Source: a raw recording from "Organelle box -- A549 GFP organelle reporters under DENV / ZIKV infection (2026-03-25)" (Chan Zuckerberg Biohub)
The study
Live A549 human lung adenocarcinoma cells, each well carrying one GFP-tagged organelle marker, were imaged in 3D every 6 h on a spinning-disk confocal under four conditions: two uninfected replicate wells, Dengue virus and Zika virus.

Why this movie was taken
It is one uninfected control field (well A3) among many fields filmed with the ACTB marker, for comparison with infected wells C3 (Dengue) and D3 (Zika). Left panel: GFP-tagged ACTB, a marker for the actin cytoskeleton, as a maximum projection that may not span the whole cell depth, reduced in size, gamma 0.7; the brightest parts can saturate. Right panel: label-free phase of the same field, one plane, reconstructed from brightfield. Scale 0.353 µm per pixel. There are only 4 frames, at 0, 6, 12 and 18 h after the first; filming began a few hours after virus was added to the infected wells. Cells can move, divide or detach unseen between frames. Contrast is fixed; bleaching, drift and focus are not corrected. No channel marks infection, and fields of one well may overlap.

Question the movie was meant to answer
Without virus, how do cell number, cell shape and the GFP-ACTB signal compare across 18 h, as a baseline for the infected wells?

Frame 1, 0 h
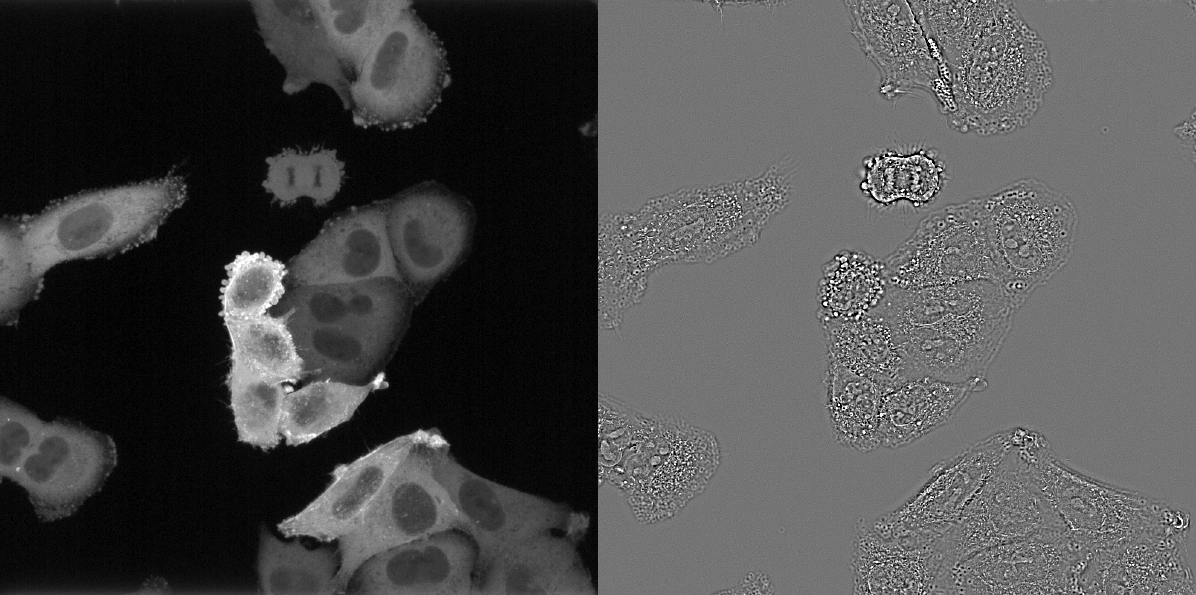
These A549 cells, a lung carcinoma line that keeps some epithelial habits, adhere in small islands and are powered by actin that cycles between soluble monomers and filaments. Filaments under the membrane resist tension, push out protrusions and, with myosin II, contract during division. GFP-ACTB reports both pools, so its brightness reflects expression and cell thickness as well as filament assembly. With no virus here, the field sets the baseline of growth, shape and actin signal for the infected wells.

The culture is sparse and proliferating. One isolated cell is in late anaphase: two parallel chromosome plates exclude the marker, and its waist is beginning to narrow, presumably through a contractile ring, although no brighter band of actin stands out there. Interphase cells are spread, with diffuse cytoplasmic GFP-ACTB, darker nuclei and brighter spots or ruffles at free edges. Stress fibres are sparse.

Expression differs severalfold between neighbours. Four strongly labelled cells adjoin much dimmer ones and may be a clone. The uppermost is rounded and covered in blebs, yet its nucleus looks intact; it could be respreading after division, detaching or stressed, so blebbing alone cannot signal infection. A dim neighbour seems to hold several nuclei or nuclear lobes, a sign of probable earlier division errors.

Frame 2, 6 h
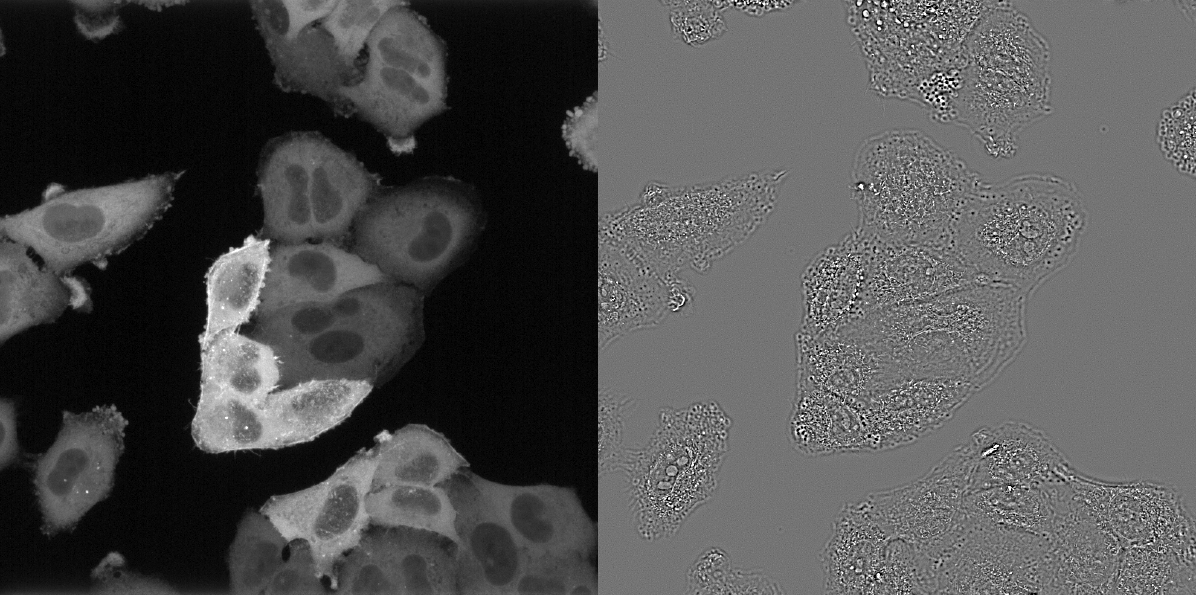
The population keeps growing and spreading, as a healthy control should. Where the anaphase cell stood, two nuclei now lie side by side in flat cytoplasm that has joined the central island. These are almost certainly its daughter nuclei, but the seam between them is too faint to tell a new cell border from failed cytokinesis. Similar nuclear pairs in the upper and lower islands suggest divisions unseen between frames.

The blebbing, strongly labelled cell has survived: it is elongated and attached, with few blebs and filament-rich edges. That favours temporary rounding, perhaps after division, over death. Its bright companions have closed most of their gaps and share a smoother outer margin, where actin bundles probably carry tension. At the lower left, a cell with a lobed nucleus has moved away from its neighbour, and cells elsewhere bear bright, crescent-shaped ruffles, probably branched actin made during protrusion.

Neighbours keep their brightness differences, so expression appears stable over 6 h.

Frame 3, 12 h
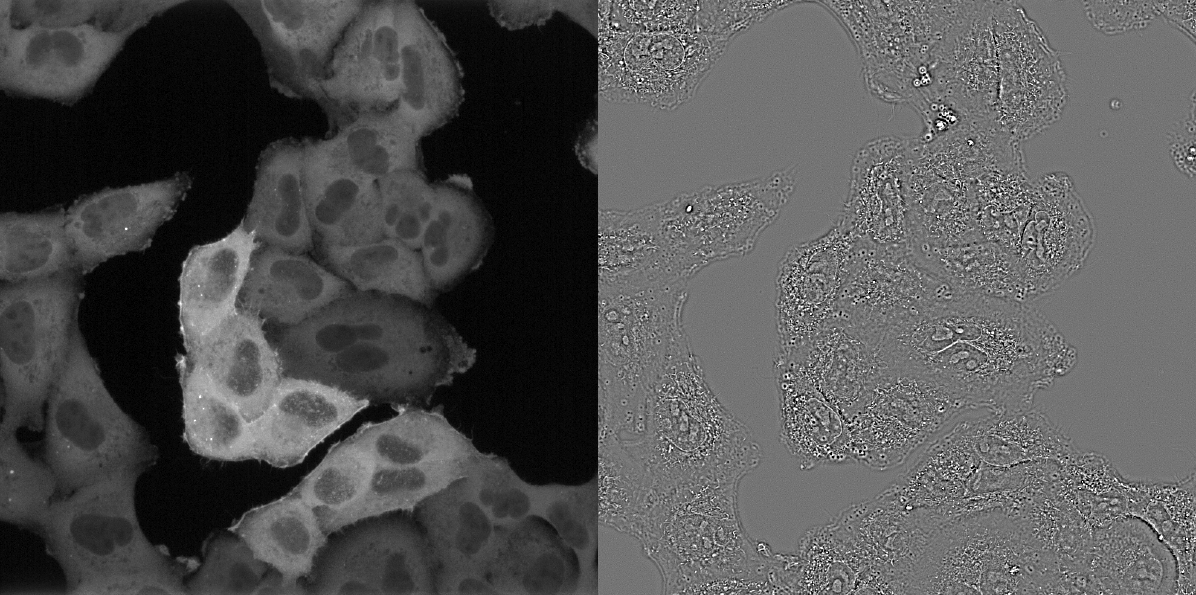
The control population keeps adding cells and closing gaps. The fate of the two daughter nuclei from the earlier anaphase is less certain than their position suggests. A border now runs beside one elongated nucleus at the top of the central island, as completed cytokinesis would leave; but the cell across it holds two nuclei with no visible border between them, so failed cytokinesis or an incoming binucleate cell remains possible. Beside them, where one cell had a lobed nucleus, a phase-dense cleft separates a cell with a cluster of small nuclei from one with a lobed nucleus, so that cell has probably divided abnormally. In the dim cell below, two nuclei now almost touch. GFP-ACTB is continuous around them, and a phase line between them stops short of the cell margins, so it is probably binucleate.

In the lower island, one strongly labelled cell has apparently become two of similar brightness, as expected if daughters inherit the parent's expression level. The four bright cells have spread over roughly 30% more area and lost most blebs. Their edges dim more than their interiors, suggesting a calmer cortex. Most neighbours also dim, so part of the fall is probably focus or thickness. Cells have filled the side opposite the central island, partly from outside the field, and a bridging cell links the upper and central islands.

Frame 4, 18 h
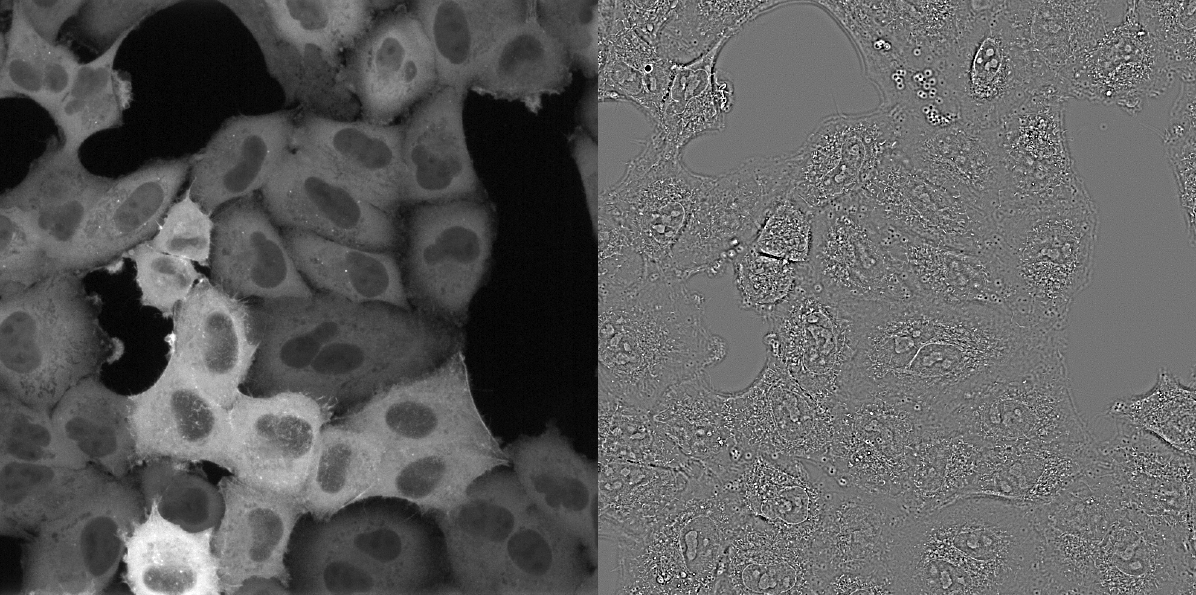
The control population is still dividing and is joining into a nearly continuous sheet. The uppermost cell of the strongly labelled group has probably just divided: two small cells of matching brightness now occupy its place, with flattened nuclei facing each other across a sharp cleft, as in late telophase or early G1. They have yet to respread.

The group has also met the lower island, closing a gap that was about 5 µm wide or less. This was advance from both sides rather than a shift of the whole group: the nearest bright cell carried its nucleus about 10 µm toward the island, cells of the island moved up to meet it, and the other bright cells moved mainly sideways. Fine GFP-ACTB spikes project over the dim neighbour, suggesting active protrusion even at cell contacts, while a smooth, concave free edge on the lower island, lined by a thin actin band, probably carries tension. The dim cell's two nuclei stay pressed together in continuous cytoplasm, strengthening the binucleate reading.

The earlier cluster of small nuclei cannot be matched confidently; two central cells have lobed nuclei, and one lies where the cluster cell would be if the cells kept their order. Cell signal has returned close to its earlier level, so bleaching does not explain the dip at 12 h. A very bright cell entering the field supplies about 6% of its signal, so mean intensity can rise without induction; wider cell cover adds more. Over 18 h, the uninfected baseline is growth, spreading and persistent uneven expression, with some abnormal nuclei.

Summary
Cell division, spreading and migration, which all rely on actin remodelling, carried this uninfected A549 population from scattered islands to a nearly continuous sheet. At 0 h, one cell was in late anaphase and many free edges bore blebs or spikes, most densely on a strongly labelled group of four. By 6 h, paired nuclei stood near the anaphase site and in two other islands, and the group's rounded, blebbing cell had spread. By 12 h, more divisions were probable in the lower and central islands, but whether the anaphase cell completed cytokinesis stayed unclear. Bright edges had smoothed and dimmed more than cell interiors, which suggests a quieter cortex. Most cells also dimmed at 12 h and largely recovered by 18 h, so bleaching is unlikely; focus or thickness could contribute. By 18 h, the group's uppermost cell had probably divided, the group and the lower island had met by advancing from both sides, and concave free edges suggested tension. Neighbours kept large GFP-ACTB differences throughout, so expression probably differs stably between lineages. Only the first mitosis was caught in progress; later divisions are inferred across 6 h gaps.

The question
The movie answers this partly. Cells in view rose from roughly 20 at 0 h to about twice that at 18 h, and the area they cover from about 35% to 79%, through division, spreading and entry from outside; the shares are unknown. Shape changed from isolated, blebby or tapered cells (0 h) to flatter cells packed edge to edge (12 and 18 h), with transient rounding around division. GFP-ACTB stayed mostly diffuse, with few stress fibres. Typical signal within cells was nearly the same at 0 and 18 h, although the field mean about doubled, mainly through wider cell cover; one arriving bright cell supplied about 6% of the 18 h total. Bright cells lost edge signal by 12 h. No wave of death is visible, although detachment could be missed. One field cannot give the variation between fields or wells, or show any viral effect.

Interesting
1. The dim central cell keeps multiple nuclei or lobes from 0 to 18 h. Phase shows a line between the two main nuclei at every time, even at 0 h when cytoplasm separated them, so it is not simply their contact. It never reaches the cell margins, and GFP-ACTB is continuous around it. A partial border, a membrane fold or overlapping cells are possible; failed cytokinesis with binucleation is fairly likely. Test with membrane and DNA dyes and faster imaging.

2. Edge blebs and spikes decline from 0 to 12 h in several cells, and fine edge texture fell over the same interval in three other uninfected fields from two wells, rising again in one by 18 h. The cells may be recovering from plating or handling, or settling as contacts form. The decline is fairly clear; the cause is uncertain. Vary time after plating and density, and image phospho-myosin light chain. Infected wells need time-matched controls.

3. Strongly labelled cells show speckles over their nuclei, clearest at 18 h. These could be nuclear actin or, at least as likely, cortical actin above the nucleus in the projection. Confidence is low. Check single z-planes with a nuclear-envelope marker, and compare with a nuclear actin probe.

